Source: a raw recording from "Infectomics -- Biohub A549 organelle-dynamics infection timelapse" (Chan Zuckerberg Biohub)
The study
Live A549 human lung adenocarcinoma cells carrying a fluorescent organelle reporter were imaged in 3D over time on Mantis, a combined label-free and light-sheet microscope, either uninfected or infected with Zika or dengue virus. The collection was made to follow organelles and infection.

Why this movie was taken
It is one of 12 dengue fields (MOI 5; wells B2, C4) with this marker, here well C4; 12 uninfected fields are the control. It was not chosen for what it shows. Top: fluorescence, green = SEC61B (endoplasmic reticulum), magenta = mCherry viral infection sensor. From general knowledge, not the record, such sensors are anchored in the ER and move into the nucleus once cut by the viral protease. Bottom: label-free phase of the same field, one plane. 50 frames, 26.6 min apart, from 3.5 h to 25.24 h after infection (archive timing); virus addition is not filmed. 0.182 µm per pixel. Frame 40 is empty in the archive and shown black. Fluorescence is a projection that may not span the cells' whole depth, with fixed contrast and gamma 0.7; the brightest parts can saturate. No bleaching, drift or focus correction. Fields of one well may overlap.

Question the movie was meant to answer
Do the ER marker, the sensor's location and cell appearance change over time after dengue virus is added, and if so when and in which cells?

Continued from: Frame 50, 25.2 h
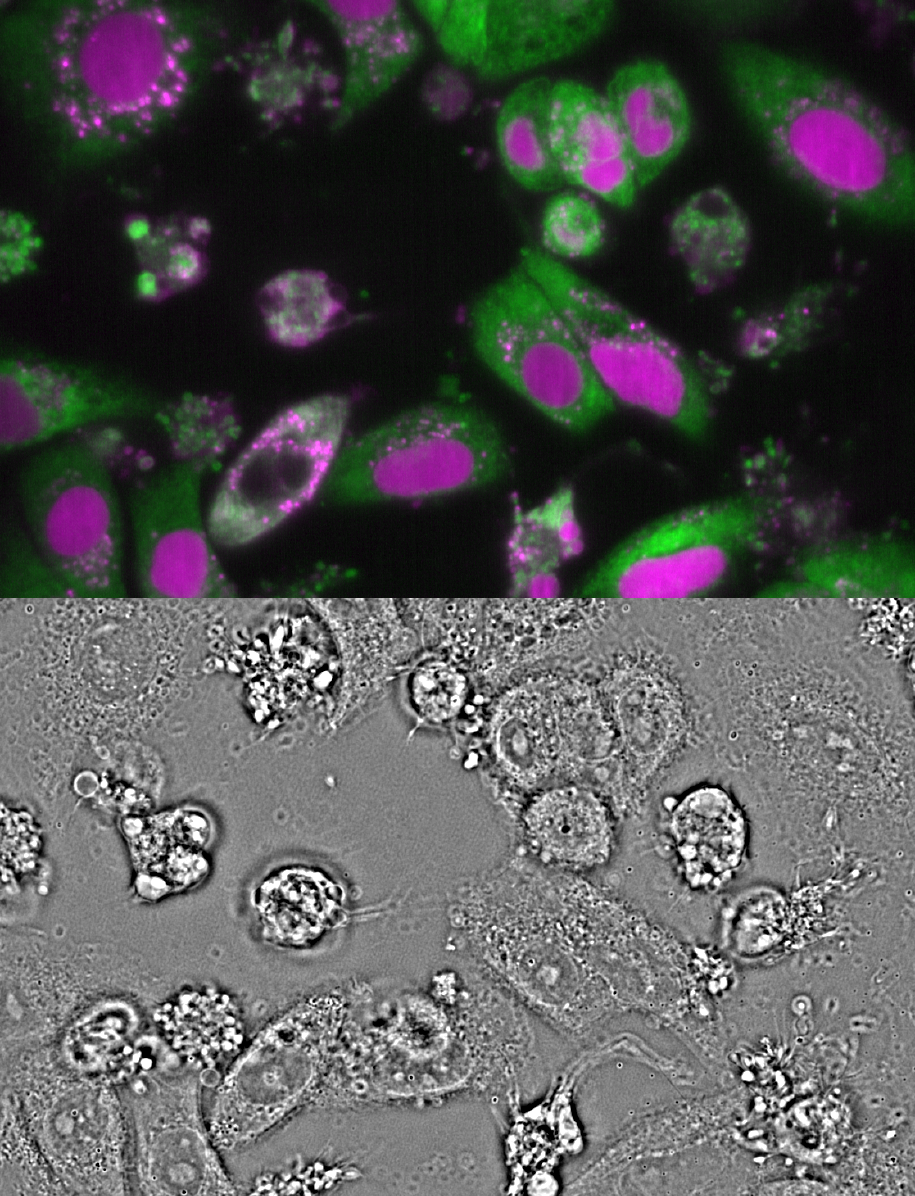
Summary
These A549 cells carry an ER marker, SEC61B, and a sensor expected to stay on the ER until dengue NS2B-NS3 protease frees it to enter the nucleus. At 3.5 h the sensor sits in cytoplasmic puncta and diffusely over the ER, and most nuclei are dim. Nuclear signal starts to rise at about 5 to 7 h, climbs steadily and fills most nuclei by 9.7 h, at different rates in different cells. Diffuse cytoplasmic sensor falls by about two-thirds relative to SEC61B, as expected if the ER-bound pool is cut and moves. The puncta remain, probably as a separate, perhaps lysosomal, pool. Three cells divide between 9.7 and 11.5 h, and the daughters re-import the sensor. Deaths begin at 14.6 h and reach roughly fourteen by 24.4 h, not counting a corpse that appears at the upper right edge. Most dying cells stay spread, with smooth, filled nuclei, until they contract and bleb within one 27-minute interval. Some nuclei fragment, which favours apoptosis. Many survivors keep filled nuclei and a continuous SEC61B signal at 25.2 h. One spindle cell never clearly switches.

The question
Largely answered. The sensor's location changes: nuclei are mostly dim at 3.5 h and filled in most cells by 9.7 h, while the spindle cell's nucleus is still dark at 25.2 h. Three uninfected fields, filmed alike, keep dark nuclei and steady or rising cytoplasmic sensor throughout, even in a strongly expressing cell, so leak, expression and imaging cannot easily explain the switch. A second field of this well repeats it, but is not an independent replicate, and the other infected well appears to lack the sensor. The onset fits a similar ER-anchored sensor, which entered nuclei from about 8 h after dengue infection (PMC9640912). Cell appearance changes later, through abrupt deaths from 14.6 h (18.1 and 25.2 h show the bodies). The uninfected fields show no such deaths and the second field of this well does; a field of the other infected well shows only a few, mostly late, so the pace may vary. SEC61B shows no gross collapse or rearrangement before death. Its cytoplasmic brightness falls by about a quarter, as in two of the three uninfected fields, so this is not specific to infection; fine remodelling cannot be judged in this projection. Focus shifts hide the spread cells' fluorescence at 23.9 and 24.8 h, and a missing frame loosens timing near 21 h.

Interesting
1. The spindle cell is the same granule-packed cell that blebbed from 3.9 h and again from 12.8 h. It recovered and spread with its sensor still over the ER, like an uninfected cell. It may have escaped, restricted or delayed infection. I am confident of the location, but unsure of the cause. Staining this cell for NS3 and double-stranded RNA after filming would test it.

2. Cells with strong nuclear sensor still divided, and one pair of daughters refilled their nuclei within about 27 minutes, suggesting import of already freed sensor. I am fairly confident. Adding a protease inhibitor just before mitosis should leave refilling intact, whereas blocking import should stop it.

3. Sensor level predicted death poorly. At 13.7 h, ten tracked cells that later died spanned about 0.3 to 1.0 of the display range in nuclear sensor, and three tracked survivors, at about 0.5 to 0.8, fell inside that span. Death may depend on host state or a later viral step. I am moderately confident, because the sample is small and the brightest nuclei saturate. Tracking single cells with a caspase reporter and a viral RNA readout, with and without caspase inhibition, would test it.

